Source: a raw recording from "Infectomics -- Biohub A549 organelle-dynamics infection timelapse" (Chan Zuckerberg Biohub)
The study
Live human lung adenocarcinoma cells (A549) carrying fluorescent reporters were imaged in 3D over time on Mantis, a combined label-free and light-sheet microscope. With these markers, 81 fields were filmed in each of three wells: uninfected (B2), dengue virus at MOI 5 (B3) and Zika virus at MOI 5 (B4).

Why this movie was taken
It is one dengue-well field from this systematic collection, not chosen for what it shows, so it may be uneventful. Left: fluorescence, green = CAAX-mScarlet (plasma membrane), magenta = H2B-IFP (nucleus). Right: label-free phase of the same field, one plane. No channel reports which cells are infected. There are 11 frames, 120 min apart, from 5 h to 25 h after infection (taking the archive's 'hours post perturbation' as the first frame); 0.260 µm per pixel. The fluorescence is a projection that may not span the cells' whole depth, reduced in size, at gamma 0.7 and fixed contrast; the brightest parts can saturate. Bleaching, drift and focus were not corrected. Fields of one well can overlap, so they are not independent replicates.

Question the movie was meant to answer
What, if anything, changes in the cells' membranes, nuclei and label-free appearance between 5 h and 25 h after dengue virus was added?

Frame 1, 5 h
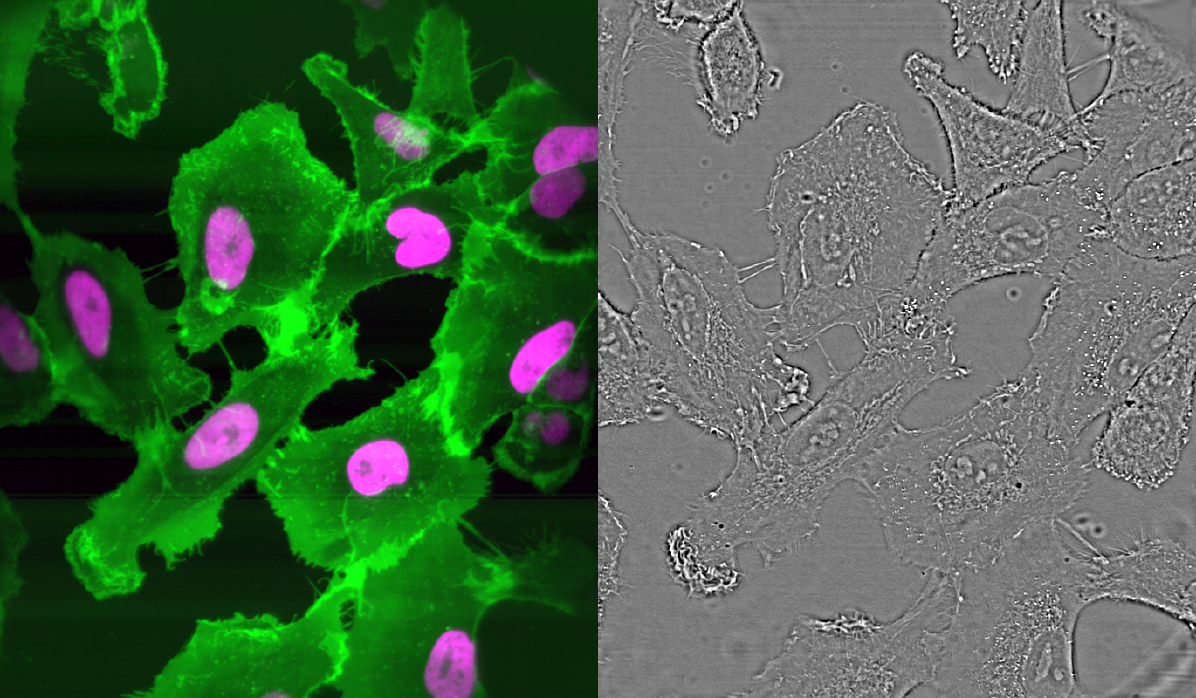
These are A549 cells, a lung adenocarcinoma line of alveolar epithelial origin, growing as a loose sheet. CAAX-mScarlet is lipid-anchored to the plasma membrane and outlines edges, protrusions and contacts. H2B-IFP is built into nucleosomes, so it maps chromatin and leaves nucleoli as dark gaps. Phase, which follows refractive index, adds the unlabelled organelles.

Dengue is a positive-strand RNA virus. From other work, it enters by endocytosis, fuses in acidified endosomes, then translates and replicates on remodelled ER, with progeny usually released from roughly half a day onward. At MOI 5 many cells probably took up virus, but nothing here marks which ones, and neither reporter labels the ER. The movie can therefore reveal only downstream effects on shape, adhesion, chromatin, division or survival.

At 5 h the cells look healthy and motile. Most are flat and spread, with fine filopodia or retraction fibres along their margins and a ruffled end on the elongated central cell. A few are compact: two small adjoining cells at the right side, with matched dim nuclei, are perhaps daughters still respreading. Membrane signal is strongest where neighbours overlap or interdigitate. Nuclei are mostly smooth ovals; one is deeply notched, a shape also seen in the uninfected well. Phase-dense granules, probably lysosomes, lipid droplets and mitochondria, cluster around nuclei. I see no mitotic figure and no clear blebbing or nuclear fragmentation, as expected this early whether or not cells are infected.

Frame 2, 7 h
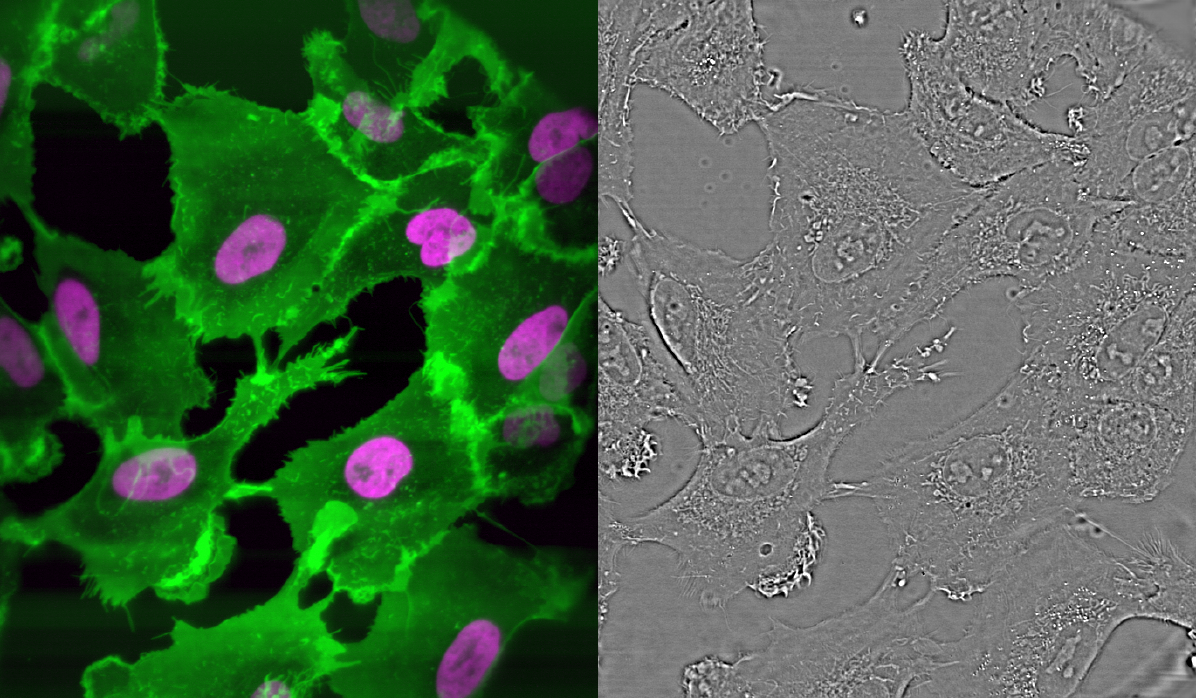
The sheet is rearranging by ordinary crawling. The elongated central cell has moved its nucleus and body away from its former contact site, and the end it left behind has narrowed into a tail. That tail ends in retraction fibres and is still tethered to the cell above, so adhesions there are probably releasing more slowly than the body advances. Its main ruffle, formerly at the far tip, now lies along the flank facing open substrate, strong in both CAAX and phase. This suggests that Rac-driven actin assembly has shifted to a new front.

Nearby, the narrow cell at the upper left has spread flat, and the cell below the centre sends a membrane tongue onto its neighbour. The notched nucleus now looks more creased, probably a reversible mechanical change, while its neighbour across the gap keeps a smooth outline. H2B is dimmer in nuclei generally, by about a third; nuclei in uninfected fields dim by a similar amount over these two hours, so this is probably bleaching or illumination, not a response of chromatin to virus.

I see no division or death, and nothing here points specifically to dengue.

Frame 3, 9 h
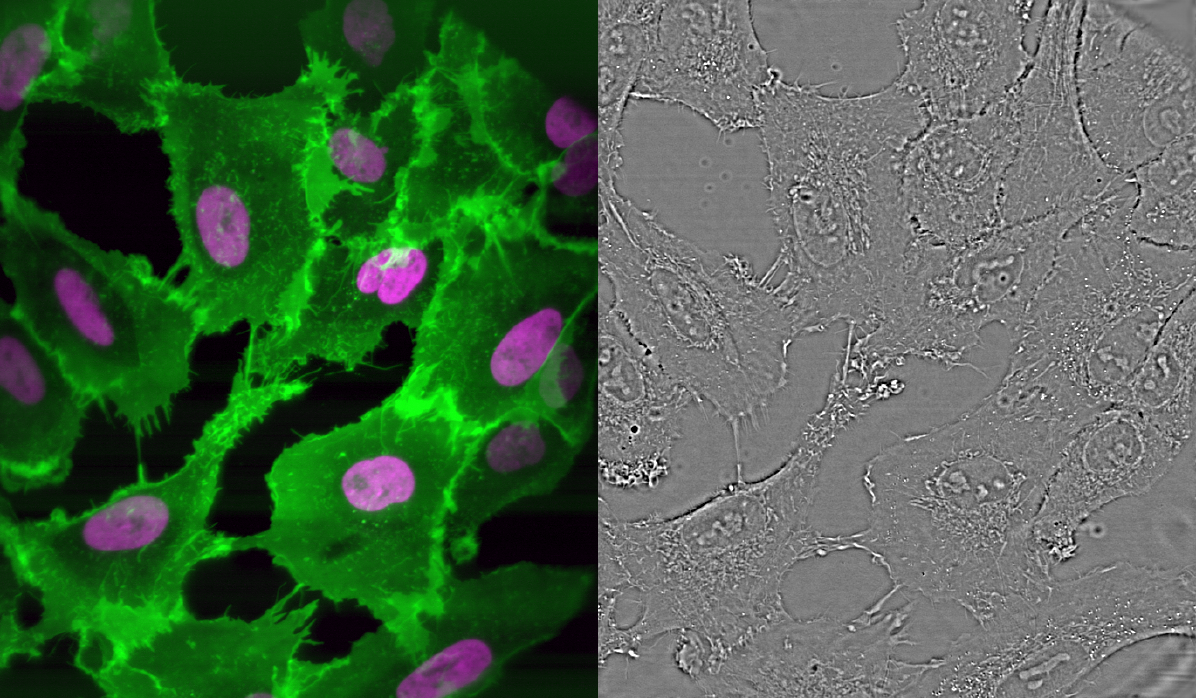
The cells keep exchanging contacts through cycles of protrusion and retraction. The elongated cell has lost its large flank ruffle and now meets the cell below in a membrane-rich overlap. Contact may have quieted the front there, although ruffles can also collapse unaided. Its tail has not released: it remains extended, and phase shows ruffling at the tip, so both ends are probably still active and pulling against each other.

The lower cell has withdrawn the tongue lying on its neighbour, leaving retraction fibres, while that neighbour pushes a smooth, broad edge into open substrate. The left cell pulls back on a taut thread still joined to the elongated cell. The cell with the notched nucleus advances into the central gap, and its nucleus moves with it. The cleft persists, so my suggestion of a quickly reversible fold is weaker; a stable lobulation fits better.

I see no division or death. This motility is compatible with infected or uninfected cells, so a dengue effect cannot be inferred.

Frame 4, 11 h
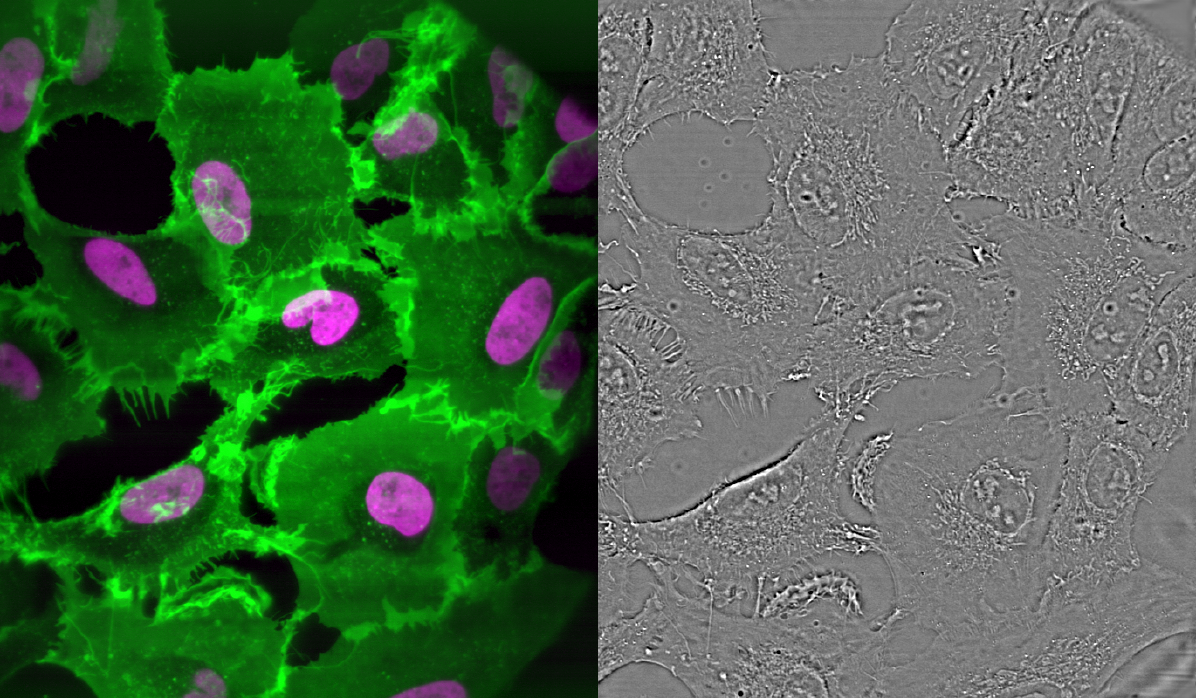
The elongated cell is reversing. Its nucleus and body have moved toward the supposed tail, which is shorter and thicker and spreads fine processes onto the cell with the notched nucleus. My "slow-releasing tail" reading therefore needs correcting: this end stayed adhesive and has probably won the tug-of-war, with contractility pulling the body toward it.

The left cell has lost its thread to the elongated cell and now meets the notched-nucleus cell, leaving retraction fibres along its free edge. That contact narrows the central gap. The notched nucleus has moved with its cell and is now kidney-shaped, so its cleft persists while its outline deforms.

Two new ruffles face the remaining gaps: stacked, curved folds on the lower cell, and a crescent on the neighbour to its upper right. Both are strong in CAAX and phase, suggesting local Rac-driven actin assembly, perhaps with macropinocytosis.

I see no division or death. Such vigorous membrane activity argues against general decline but does not reveal infection status.

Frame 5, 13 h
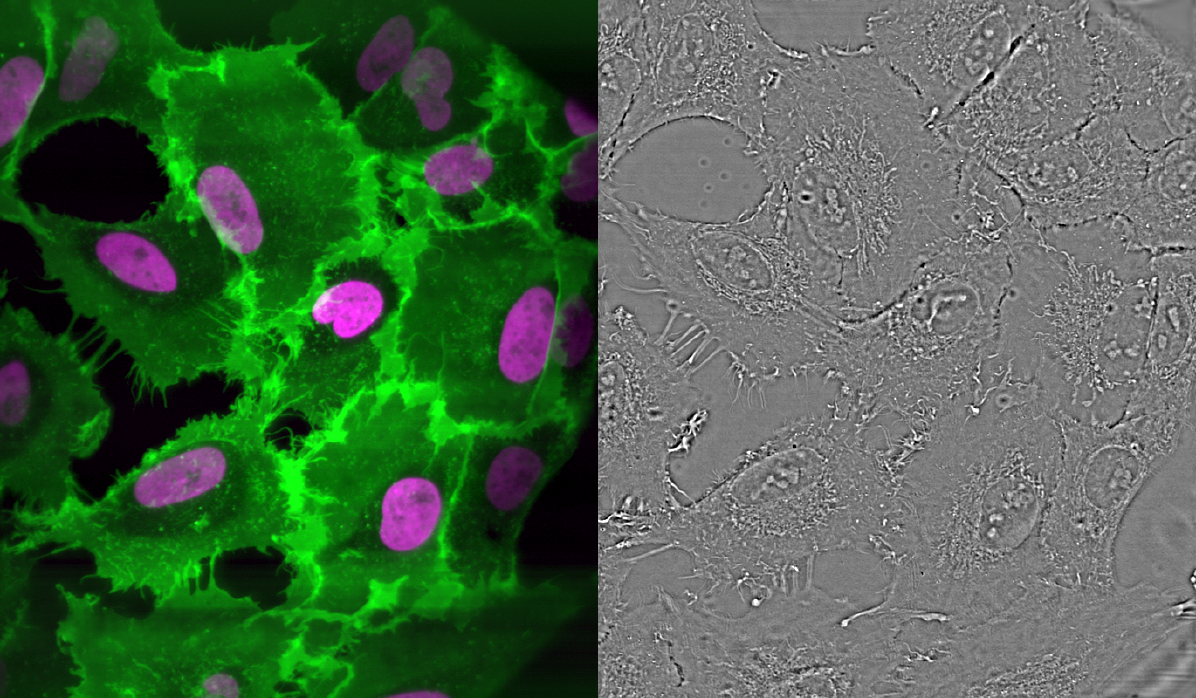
The elongated cell has ended its tug-of-war by spreading. Its thick, adhesive end has merged into a broad body, and a fringed margin now extends from its lower side into the gap there. Tension along its long axis has probably relaxed as new adhesions formed around more of its edge.

Its neighbour to the right has advanced on two sides, meeting the elongated cell in a bright, interdigitated border and reaching the notched-nucleus cell. Only a small hole remains of that arm of the central gap. The two large ruffles are gone; the crescent has given way to contact, which fits contact-dependent quieting of protrusion. Elsewhere, the left cell and its outer neighbour are drawing apart on retraction fibres, and the outer cell has raised a new ruffle.

The notched nucleus is more compact with its cleft intact, probably reflecting its cell's narrower footprint; I see no mitotic condensation. There is no clear death or dengue-specific change, even at an age when progeny release could be starting.

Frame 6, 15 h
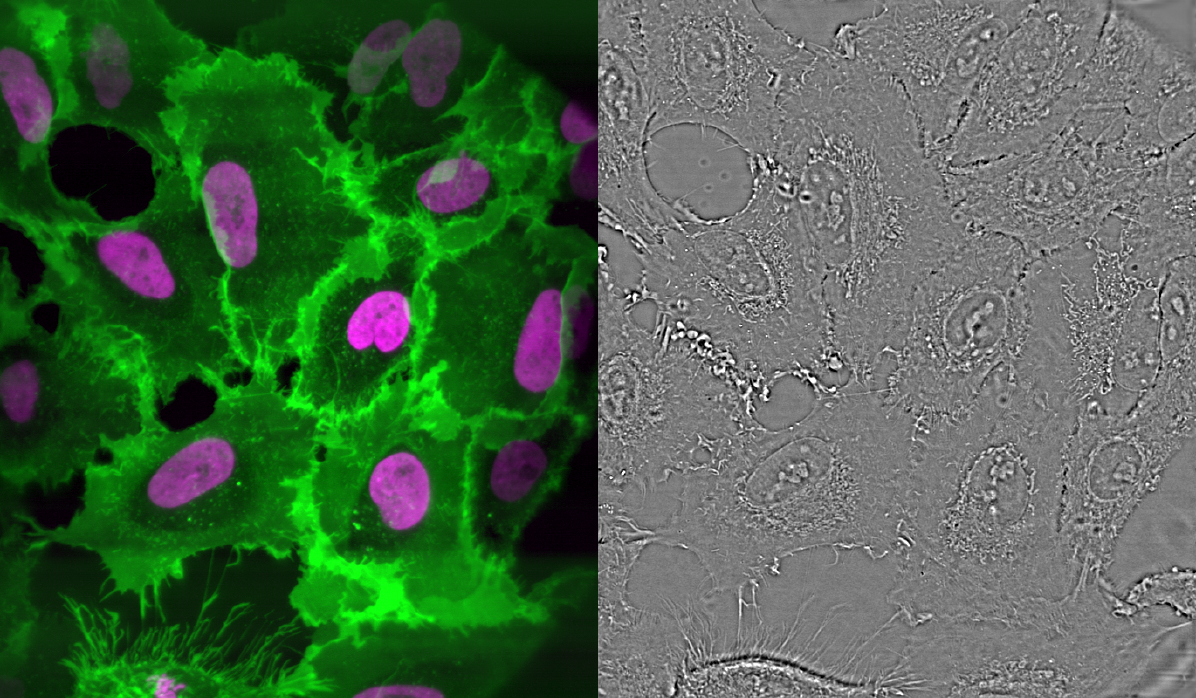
The sheet is closing its gaps while one cell at the lower edge detaches and rounds up. At 13 h that cell was flat with a dim nucleus; now its body has shrunk to a thick, phase-dense dome ringed by long retraction fibres still fixed to the substrate, and the visible H2B is brighter and irregular. Mitotic rounding is the likeliest reading: the cortex contracts as chromatin condenses, while the fibres preserve the adhesion footprint for respreading. The frame edge cuts it off, so I cannot exclude death, and I see neither a metaphase plate nor chromosome separation.

The elongated cell has spread into the central gap, leaving only small holes. The left cell and its outer neighbour have re-met along a ruffled, phase-dense seam, so their separation at 13 h was temporary. The smooth-edged opening above them has also shrunk. The notched-nucleus cell is flatter and broader, its cleft intact. Nothing here is specific to dengue.

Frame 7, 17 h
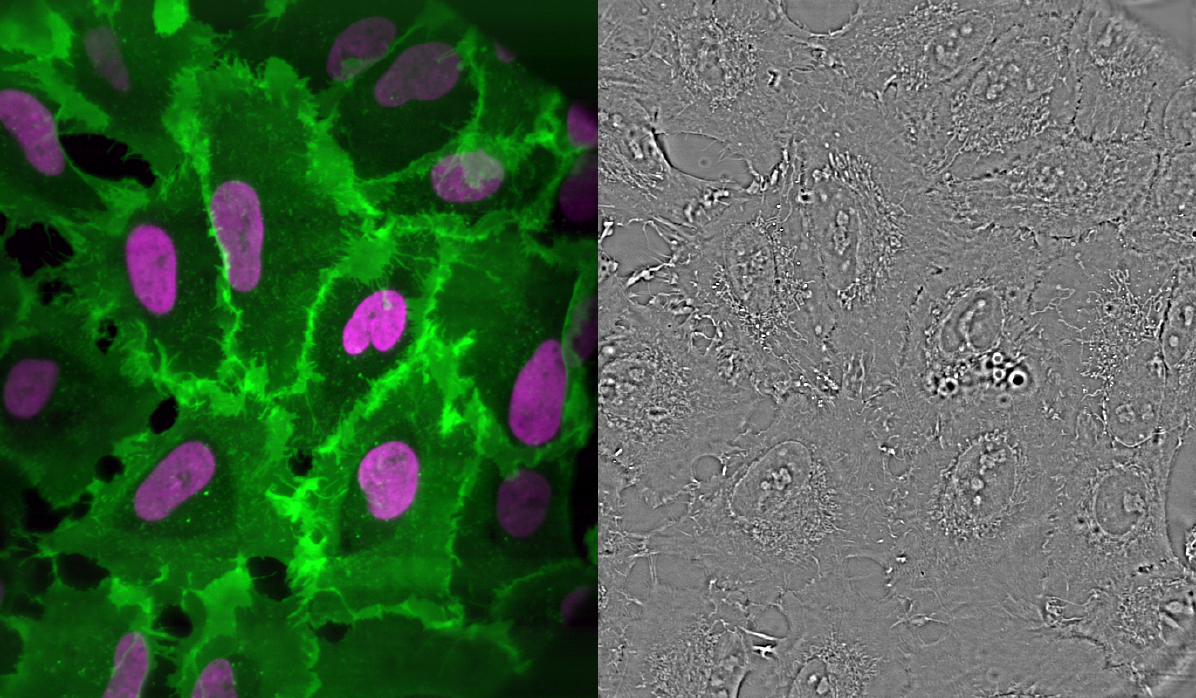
The rounded cell at the lower edge has most likely divided, and its daughters have already respread. In place of the phase-dense dome and its fibres lie two flat cells with smooth oval nuclei of similar size, and fringed lamellae fill much of the gap around them. This strengthens the mitotic reading over death, although separation happened between frames. A completed division at 17 h shows that this cell was not arrested, but its infection status is unknown.

The sheet is also more continuous. Neighbours have invaded the smooth-edged opening at the upper left, and the left cell has turned its nucleus as it reoriented. The notched-nucleus cell now shares a longer, straighter border with the cell below; its cleft is deeper.

A cluster of refractile spheres has appeared in phase beside that nucleus, without matching CAAX rims. In an overlapping field from the same imaging round, the cluster lies about 9 µm away relative to the same nucleus, which has kept its place. The spheres therefore move independently of the cell and are most likely loose debris or vesicles on top of the sheet, not its own macropinosomes or lipid droplets.

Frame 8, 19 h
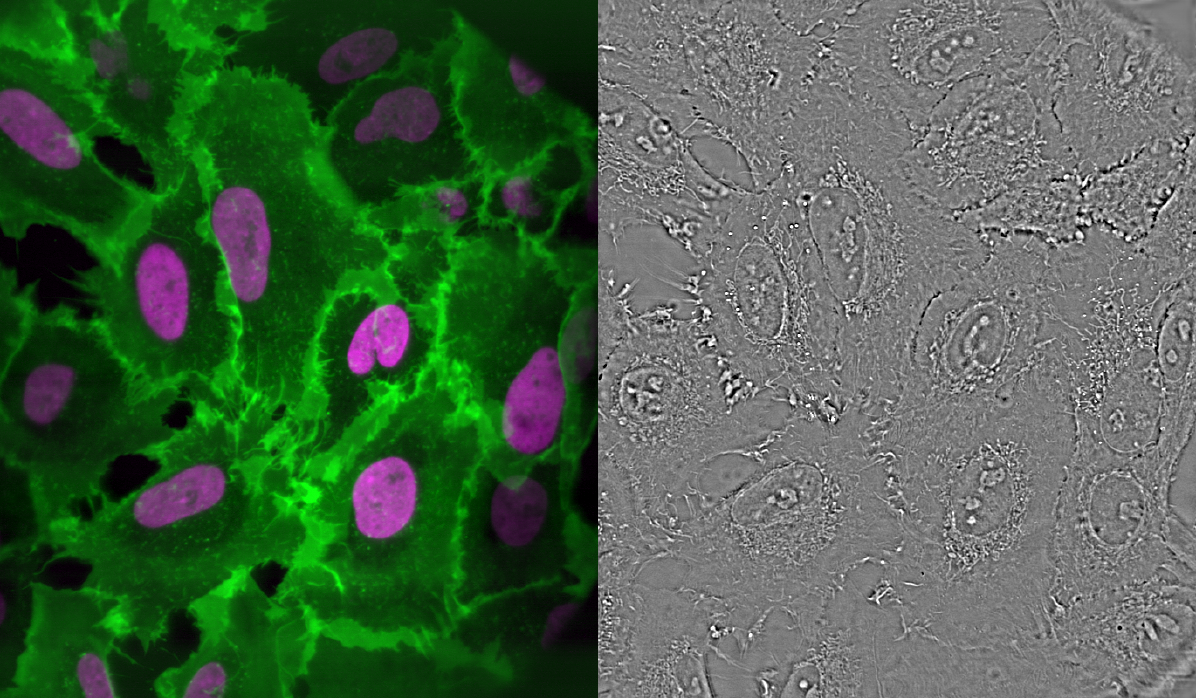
A second cell, at the upper right, has most likely divided. At 17 h it was flat with one large oval nucleus; now two small, compact H2B nuclei lie side by side in two phase-dense, granular bodies with beaded, fringed margins. They look like daughters respreading in early G1 while their nuclei are still re-expanding. Mitosis itself fell between frames. An overlapping field shows the adjacent cell's nucleus still in its own cell beside the new pair, so a neighbour moving in does not explain the second nucleus, and the paired, spreading bodies argue against apoptotic fragments. Division thus continues in this dengue-exposed field, although this cell's infection status is unknown.

The refractile spheres beside the notched nucleus have gone while that cell stays flat, as expected of debris drifting over the sheet. The nucleus keeps its cleft.

Closure has partly reversed: cells on the left have retracted, widening gaps there, while fringed processes still interdigitate at the central junction. I see no clear death or dengue-specific change.

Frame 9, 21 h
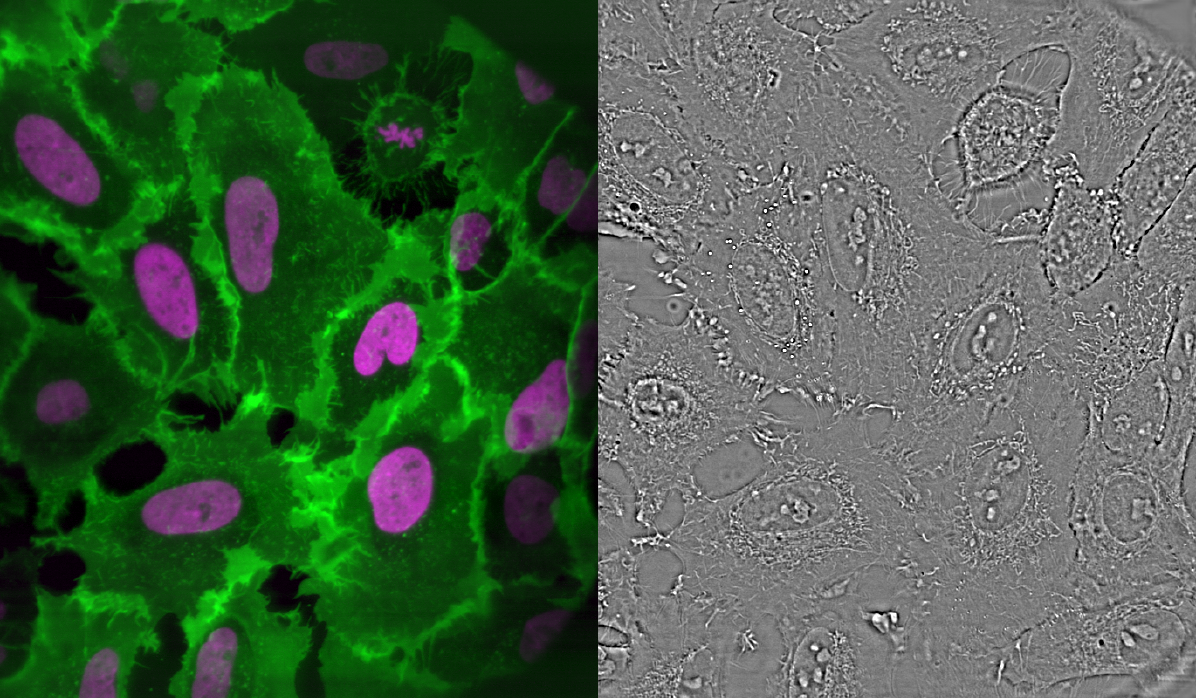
A third cell is dividing, and this time mitosis itself is caught. At the upper right, the cell that at 19 h was flat with a dim, lobed nucleus has rounded into a granular body. Its H2B is condensed into a short, ragged bar with projecting arms, fitting late prometaphase or early metaphase: the envelope has probably broken down and spindle microtubules are aligning the chromosomes. CAAX-rich retraction fibres radiate across the cleared substrate, keeping the rounded cell anchored while its cortex contracts.

Just below it, the two presumed daughters have moved apart, and their nuclei are larger, with mottled chromatin. That strengthens the early G1 reading over apoptotic fragments.

The central junction has loosened again, opening a hole crossed by thin fibres, while the small upper-left opening has closed, so gap closure remains reversible. The notched nucleus keeps its cleft. This cell has entered mitosis at 21 h, but its infection status is unknown; I see no clear death or dengue-specific change.

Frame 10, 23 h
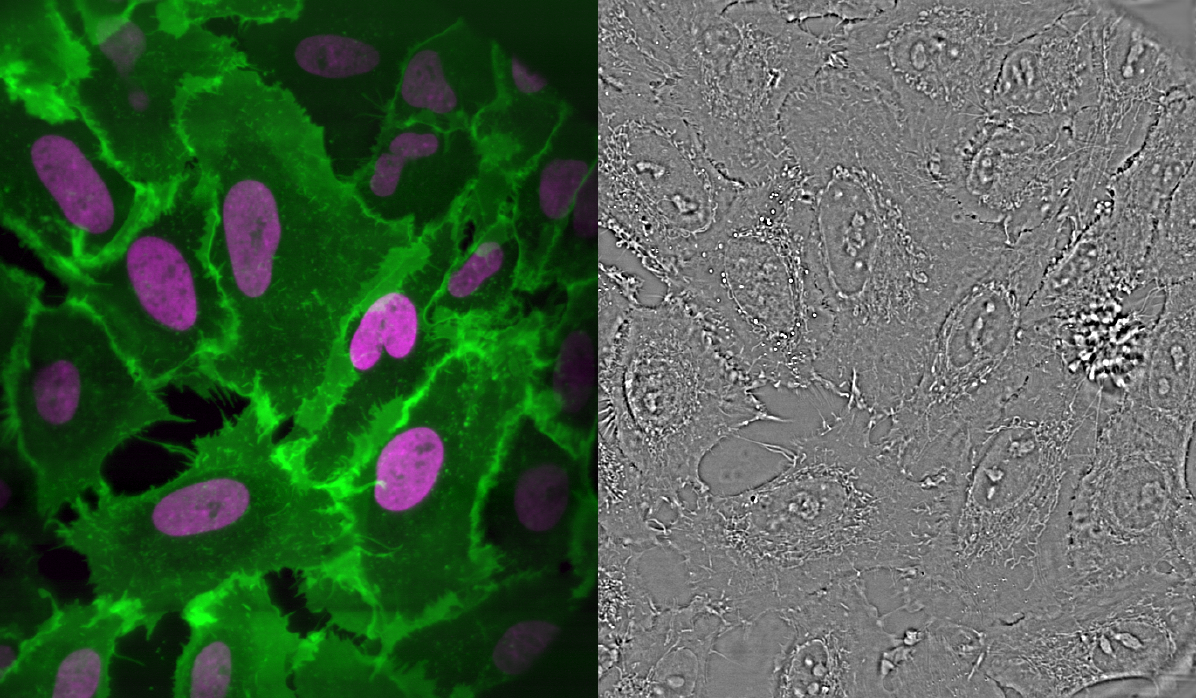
The dividing cell at the upper right has completed mitosis, while a cell on the right side has probably begun to die. Where the metaphase-like chromosomes and retraction fibres were, two flat daughters now have separate interphase nuclei with nucleoli visible in phase, and their lamellae cover the cleared substrate. One daughter's nucleus is bilobed. Its mother's nucleus was already lobed at 15–19 h, so lobulation has returned after the envelope broke down and re-formed; that points to a tendency of this lineage more than to an accident of one mitotic exit.

Farther down that side, a flat cell's bright H2B nucleus has vanished. Next to its former place, phase shows a compact ball of coarse, refractile blebs on fine threads over tangled CAAX membrane, and neighbours have spread into the vacated area. An overlapping field shows the same loss of H2B and the same ball. Apoptosis with detachment fits best; the body may sit above the projected depth, hiding its H2B. A rounded mitotic cell remains possible. Dengue can kill A549: in other work about 16% of cells had fragmented DNA content after MOI 5 in a 48 h infection (PMC3817122). Cells also die spontaneously, so one candidate death cannot be assigned to virus.

The left-central gap has widened on retraction fibres.

